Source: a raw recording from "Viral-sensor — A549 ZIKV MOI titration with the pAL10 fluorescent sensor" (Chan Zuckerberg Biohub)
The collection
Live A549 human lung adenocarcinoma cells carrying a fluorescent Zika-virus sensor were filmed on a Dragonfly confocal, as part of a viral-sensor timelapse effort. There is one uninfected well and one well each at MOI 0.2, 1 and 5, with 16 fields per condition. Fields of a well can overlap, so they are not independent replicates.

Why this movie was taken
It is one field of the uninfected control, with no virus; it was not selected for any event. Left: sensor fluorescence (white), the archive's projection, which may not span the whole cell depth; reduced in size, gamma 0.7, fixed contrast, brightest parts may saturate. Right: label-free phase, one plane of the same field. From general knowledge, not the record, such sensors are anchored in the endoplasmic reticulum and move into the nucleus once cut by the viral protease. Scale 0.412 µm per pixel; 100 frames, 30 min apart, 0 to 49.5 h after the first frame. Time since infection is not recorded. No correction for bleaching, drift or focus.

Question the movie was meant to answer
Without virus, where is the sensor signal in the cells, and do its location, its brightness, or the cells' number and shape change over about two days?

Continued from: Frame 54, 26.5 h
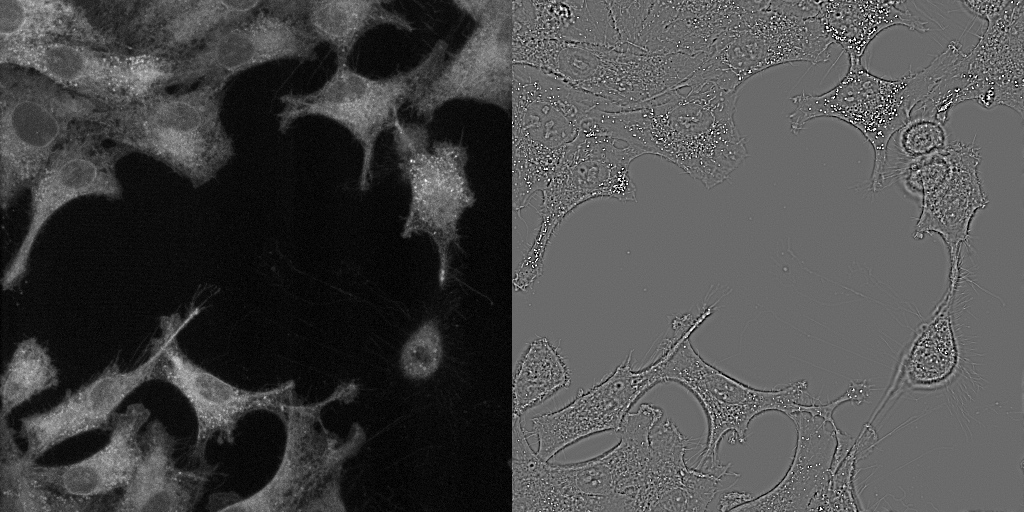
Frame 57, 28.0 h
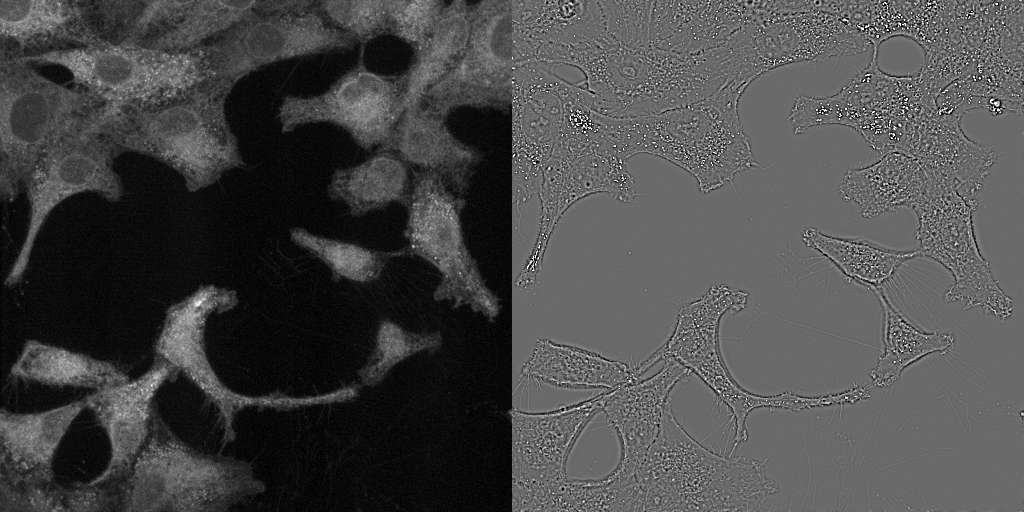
The central cell was entering mitosis at 26.5 h, which settles my doubt about simple tension release. The dark patch inside its sensor signal then was probably condensed chromosomes, since mitotic ER is generally kept off them. By 27.0 h it is two round bodies, and the daughters respread out of step: the upper pushes out a thin, sensor-poor sheet at 27.5 h while its sister is still round. By 28.0 h both are spread, joined by a thin strand that may be an intercellular bridge. Their nuclei are not yet distinct, probably because the cells are thick and newly divided.

The upper right pair is also confirmed as a division: both bodies flatten by 27.0 h, and nuclei reappear by 27.5 h, outlined and not brighter than the cytoplasm.

Below, a cell lengthens its right arm until it meets the lower daughter, while the cell beneath that arm thins to a strand and leaves view. The puncta-rich cell replaces its lower tail with a broad front.

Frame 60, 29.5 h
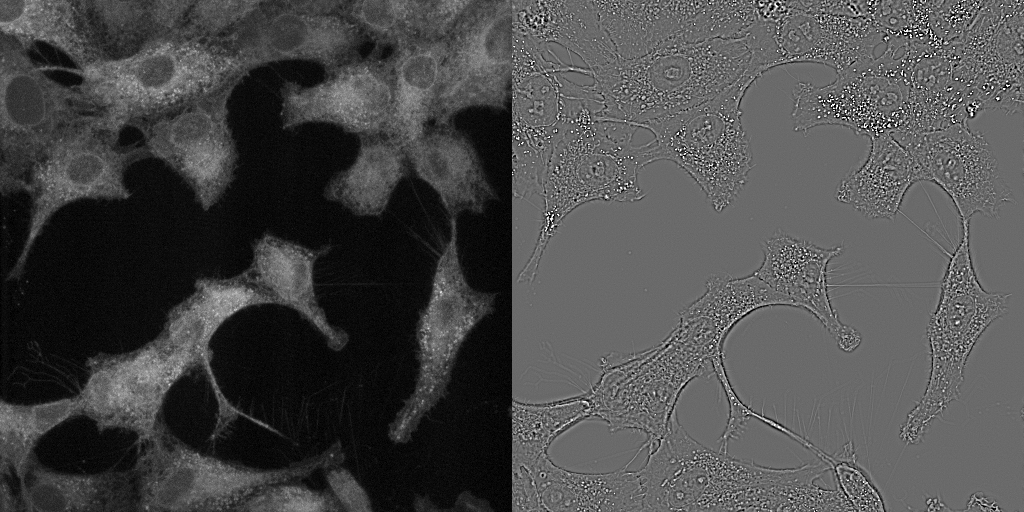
The two daughters crawl apart and pull their link taut until it fails. At 28.5 h a straight, sensor-poor strand still joins them; by 29.0 h it is gone, leaving abscission and mechanical breakage equally possible.

Each daughter is captured by a new contact. The upper one pushes a ruffle toward the island and joins its tall arched cell by 29.0 h, stretching its cord to the puncta-rich cell. By 29.5 h that cord has given way to fine threads, and a new ruffle-tipped process points down. The lower daughter meets the arched cell's long arm, then crawls down to the edge of view, drawing the arm into a thread and leaving a row of fibres.

The puncta-rich cell follows its new front downward, its broad upper contact reduced to a tapered tether, while the left-hand cell is drawn into the island.

The upper daughter's nucleus is now a dim oval, supporting thickness and recent division, rather than cleavage, as the reason it was indistinct at 28.0 h.

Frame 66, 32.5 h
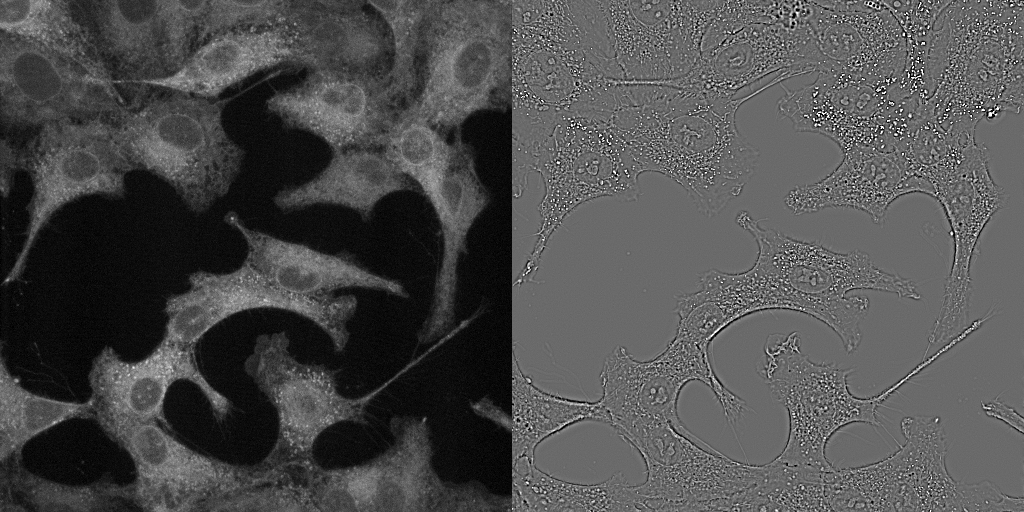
The puncta-rich cell repolarises by about a right angle or more, its new front emerging as the old rear is still being pulled out. By 30.0 h its upper tether is reduced to fibres and it runs downward; by 31.0 h it swings left, building a ruffle that becomes a broad, sensor-poor lamellipodium at 32.0 h, then narrows. Its rear is left as a long, thin tail, probably still held by old adhesions.

A cell of the upper right group extends into the vacated space, reaching along the abandoned fibres, which may guide it. The arched cell's long arm loses the lower daughter by 30.0 h, shortens to a stub and refills with sensor. The downward process I gave the upper daughter now seems to be the arched cell's; the daughter itself stretches into a spindle with a clear, dim nucleus.

Flattening cells at lower left also show rimmed, dim nuclei. One rounded nucleus at upper right contrasts less with its cytoplasm, probably from overlying ER.

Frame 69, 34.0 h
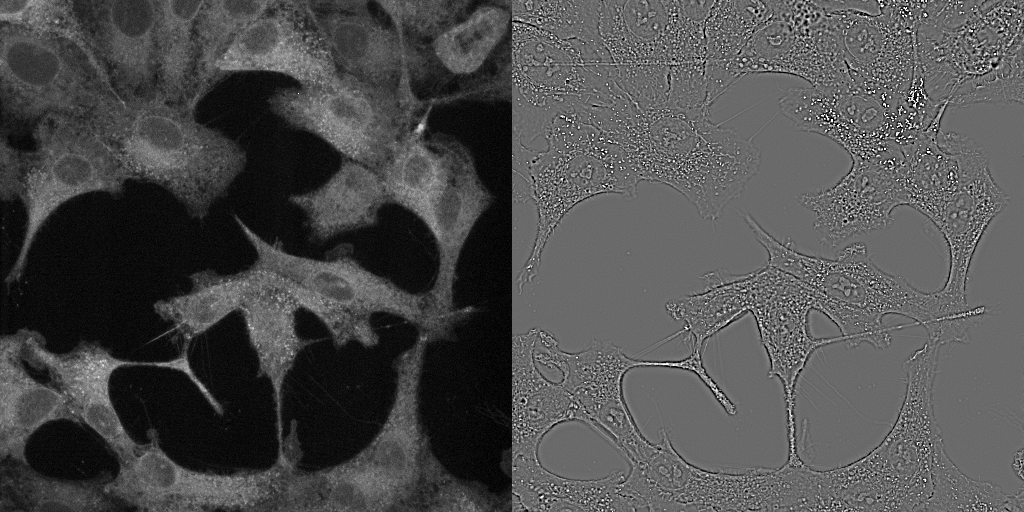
The puncta-rich cell's new front finds a partner and turns into traction. Its ruffle meets the underside of the arched cell by 33.0 h, the contact broadens by 33.5 h, and the body then hauls itself up while its lower attachment thins to a cord. Its old right-hand tail stays anchored.

The arched cell shifts up and right, drawing its broad link to the left-hand cell into a thin strand by 34.0 h. The downward process I assigned to the arched cell now hangs from a three-way junction corded to both cells, so its ownership is uncertain. The spindle daughter and a cell extending from below reach toward the upper right group's arm, narrowing the gaps between groups.

At upper right, a cell enters mitosis fast. Its nucleus is still intact at 33.5 h, but by 34.0 h it is compact, with an elongated dark patch inside its sensor signal, probably chromosomes already gathering toward a plate; division is not yet seen.

The puncta-rich cell's nucleus is unresolved in its narrowed body, but nuclei in flat cells stay dim.

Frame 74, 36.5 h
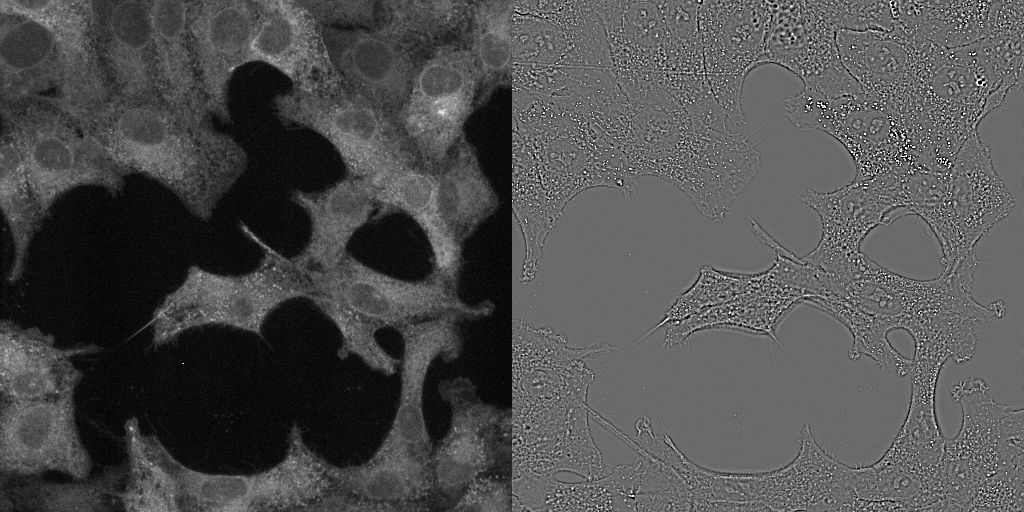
The compact upper right cell was in mitosis, now confirmed: by 34.5 h two thick bodies occupy its place, within 30 min of the dark-centred stage, and by 35.0 h both have re-formed, rimmed nuclei. They flatten, and by 36.5 h the nearer daughter has a clear rim around a dimmer nucleus. Bright signal beside that nucleus is probably clustered ER or vesicles, not nuclear entry.

The island exchanges its lower and left attachments for new ones toward the upper right. By 34.5 h the three-way junction has collapsed, leaving a short process and a thin strand. The puncta-rich cell's lower cord thins to a thread at 35.0 h and is gone by 35.5 h, as is its long right-hand tail. Freed, its body spreads alongside the arched cell, and a dim nucleus emerges among the puncta. Meanwhile the upper right group's arm joins the spindle daughter by 35.0 h and broadens, enclosing a gap.

At lower left, cells spread over the small gap while their link to the bottom cell is drawn into a cord, reduced to faint strands by 36.5 h.

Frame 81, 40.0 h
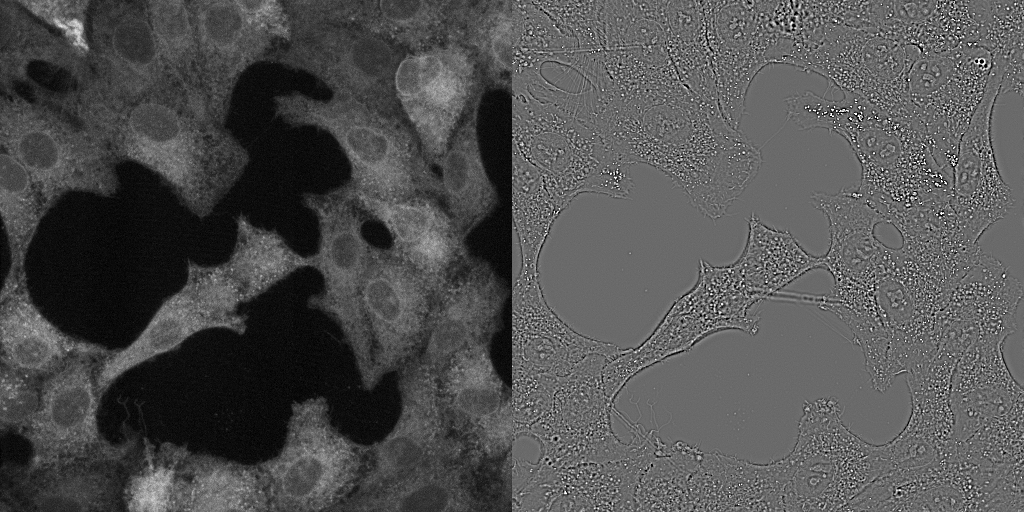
The puncta-rich cell divides, soon after its nucleus became visible at 36.5 h. By 37.0 h it is a thick round body with dark patches in its sensor, probably condensed chromosomes. By 37.5 h two bodies replace it, and both flatten by 39.0 h. The upper daughter clearly inherits puncta and respreads toward the old bright-tipped process. The daughters' nuclei are not yet distinct, so their mitotic exit is not evidence about cleavage.

Their left-hand neighbour extends a tapered process that reaches the lower-left group by 39.0 h and broadens, splitting the large gap. On the right, a narrow cell process widens into a lobe; it and a cell moving up from below fill one gap, while another shrinks to a small hole.

At the bottom, a cell rounds up by 39.0 h, leaving fibres; at upper left, by 40.0 h, a bright contracted body lies near a new fibre-crossed hole. Mitosis or death remains open for both. The upper right daughter with clustered signal becomes a bright, thick teardrop, its nucleus still rimmed; flat cells keep dim nuclei.

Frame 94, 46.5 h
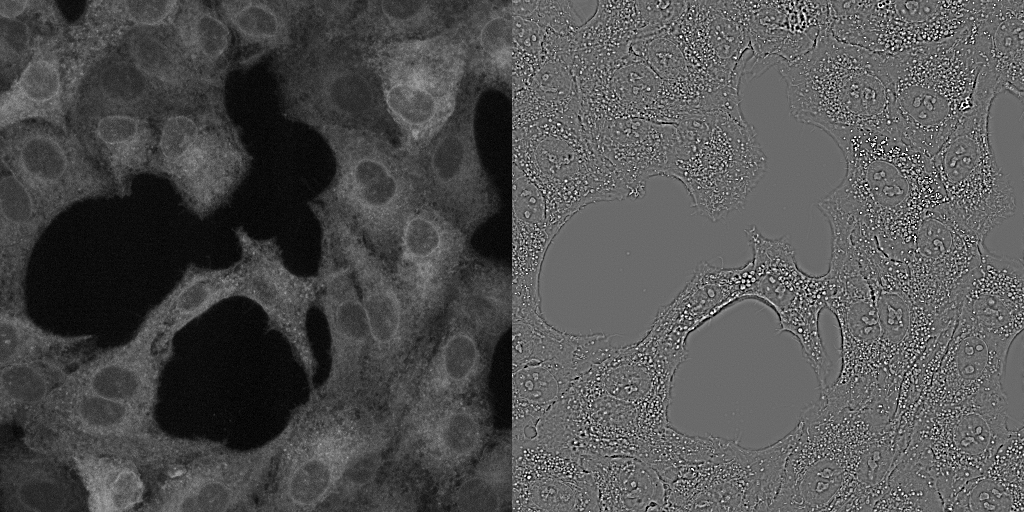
Division continues to fill the sheet, and resolved nuclei still show no sensor build-up. Both puncta-rich daughters now show dim ovals, the first by 42.0 h and the second faintly by 43.0 h, which settles their mitotic exit. At upper left, a cell spread at 42.0 h is at 42.5 h a compact body with a dark centre, probably condensed chromosomes, above a fan of retraction fibres. By 43.0 h two bodies replace it, and by 44.5 h the larger has re-covered much of that ground. Both have rimmed nuclei, dimmer than their own bright perinuclear ER but not than the sensor-poor cells around them. Above them, a rounded cell with a dark central patch at 44.5 h probably also divides, as two compact bodies follow by 45.0 h and show nuclei by 45.5 h. The contracted cells at bottom and upper left respread with nuclei, arguing against death, though I cannot identify daughter pairs.

The right-hand puncta-rich daughter lets its link thin to a thread by 43.0 h, then extends a downward arm that reaches the right-hand sheet by 46.5 h, enclosing a slit. Its left-hand neighbour's nucleus probably moves down the process into the lower-left group, ending tightly beside another, so that pair need not be one binucleate cell.

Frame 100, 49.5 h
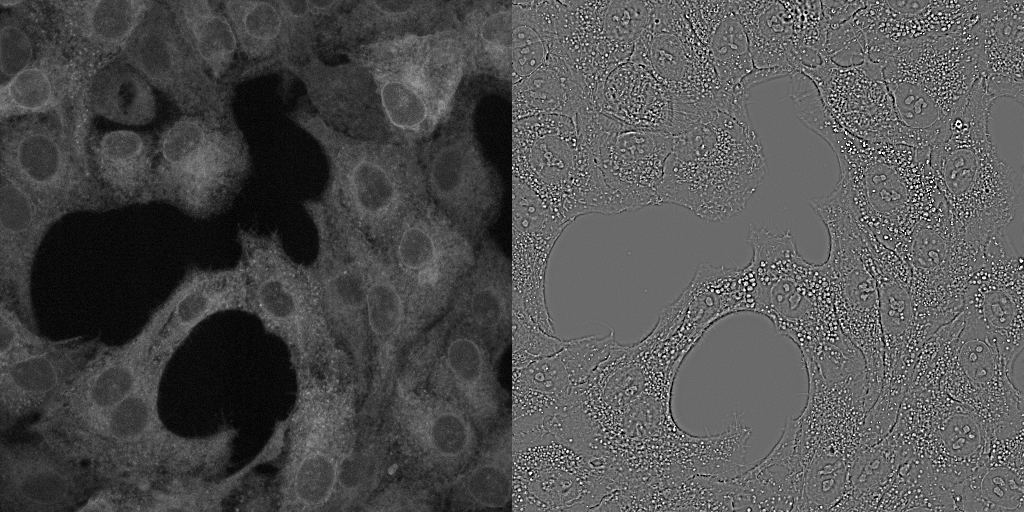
The right-hand puncta-rich daughter seals the slit beside its downward arm in steps. A cytoplasmic bridge splits the slit at 47.0 h, the upper part closes by 47.5 h, and the lower part shrinks until it is gone by 49.0 h. As the arm broadens, its nucleus becomes a clear, dim oval. The neighbouring large gap rounds up, probably because tension along its margin smooths it, yet at its base two cell edges part into a deepening notch, so joining and separation continue together.

At upper left, a spread cell with an intact nucleus at 48.5 h loses its nuclear rim by 49.0 h and is compact at 49.5 h, with an irregular dark patch where condensed chromosomes would probably exclude the ER. This is likely mitosis, but the movie ends first. A sensor-poor cell beside the upper gap also contracts, its nucleus now indistinct; its fate is open.

Across two days cell cover of this field rises from about a quarter to about four fifths, turning scattered groups into a nearly continuous sheet. Sensor brightness varies between cells, and its mean over the covered area ends about a quarter below the start. Clearly resolved interphase nuclei hold the same balance, typically about three quarters of the surrounding cytoplasm, so the sensor dims without entering nuclei.

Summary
In these uninfected A549 cells the sensor behaves like an intact ER-anchored protein: it fills the cytoplasmic mesh, outlines nuclei, and is dimmer inside them. Around it, the cells turn scattered groups into a nearly continuous sheet by crawling and dividing; cell cover rises from about 26% to 81% of the field. The tight island at 0 h loosens by 5 h and opens into a stretched chain around 9.5-15 h. Its cells build traction slowly, then release adhesions within about 30 min, as at 15 and 25 h. Cords between neighbours either fail or become paths for new spreading, as around 20 h. Divisions recur throughout: new pairs appear at about 1, 5, 8, 13.5, 16, 25.5, 26.5, 27, 34.5, 37.5, 43 and 45 h and respread, and one likely mitosis is still under way at 49.5 h. Several pass from a spread cell to two bodies in about an hour. Cells also enter from outside, so filling is not growth alone. From about 33 h lasting contacts join the groups, and by 49.5 h only a few gaps remain. No cell clearly died.

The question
The movie answers location clearly and the rest partly. Sensor stays cytoplasmic and perinuclear: clearly resolved interphase nuclei hold typically 0.7-0.8 of the signal of nearby cytoplasm at 0, 32.5 and 49.5 h. Low contrast appeared in thick, narrow or newly divided cells, and often resolved on flattening, as at 22 and 29.5 h. In the MOI 5 well, by contrast, many nuclei become several-fold brighter than their cytoplasm, a state no cell here approaches. Visible nuclei rise from about eleven to about thirty-five, including immigrants, while shapes change from isolated or stretched to closely packed. Mean signal over cell-covered area fluctuates between about 80% and 97% of its starting value to 45 h and ends about a quarter below it; a second field of the well ends similarly low. Bleaching, thickness, focus or lower expression could explain this. One field cannot represent the well.

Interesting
First, retraction fibres and intercellular cords may act as a memory of former territory. Daughters respread over fibre-marked ground at 6 and 17 h, as known from other cultured cells, where fibres guide respreading into the mother's footprint (PMC7614879). Less expected, a lamellipodium of a non-dividing cell followed a cord around 20 h. Guidance is unproven here. Laser-cutting fibres or cords, or plating cells on micropatterns, and comparing respreading directions would test it.

Second, migrating cells may shed ER-derived or sensor-bearing membrane: a broken link became rows of sensor-bearing beads at 11 h. Migrasomes form by local swelling of retraction fibres (PMC9950420), but these could be simple debris; I am unsure. Tetraspanin-4 and ER markers with high-resolution imaging would help distinguish them.

Third, phase granules and round vesicles look more abundant at 49.5 h than at 0 h. Bright granules occupy about 8% of the cell area at the start and 11% at the end, but a second field rises less and dips in between, so focus may contribute. They could be lipid droplets, lysosomes or lamellar-body-like organelles accumulating with crowding or medium ageing. My confidence in the increase is low to moderate, and in its cause low. Neutral-lipid and lysosome dyes, with density and medium changes varied separately, would test this.

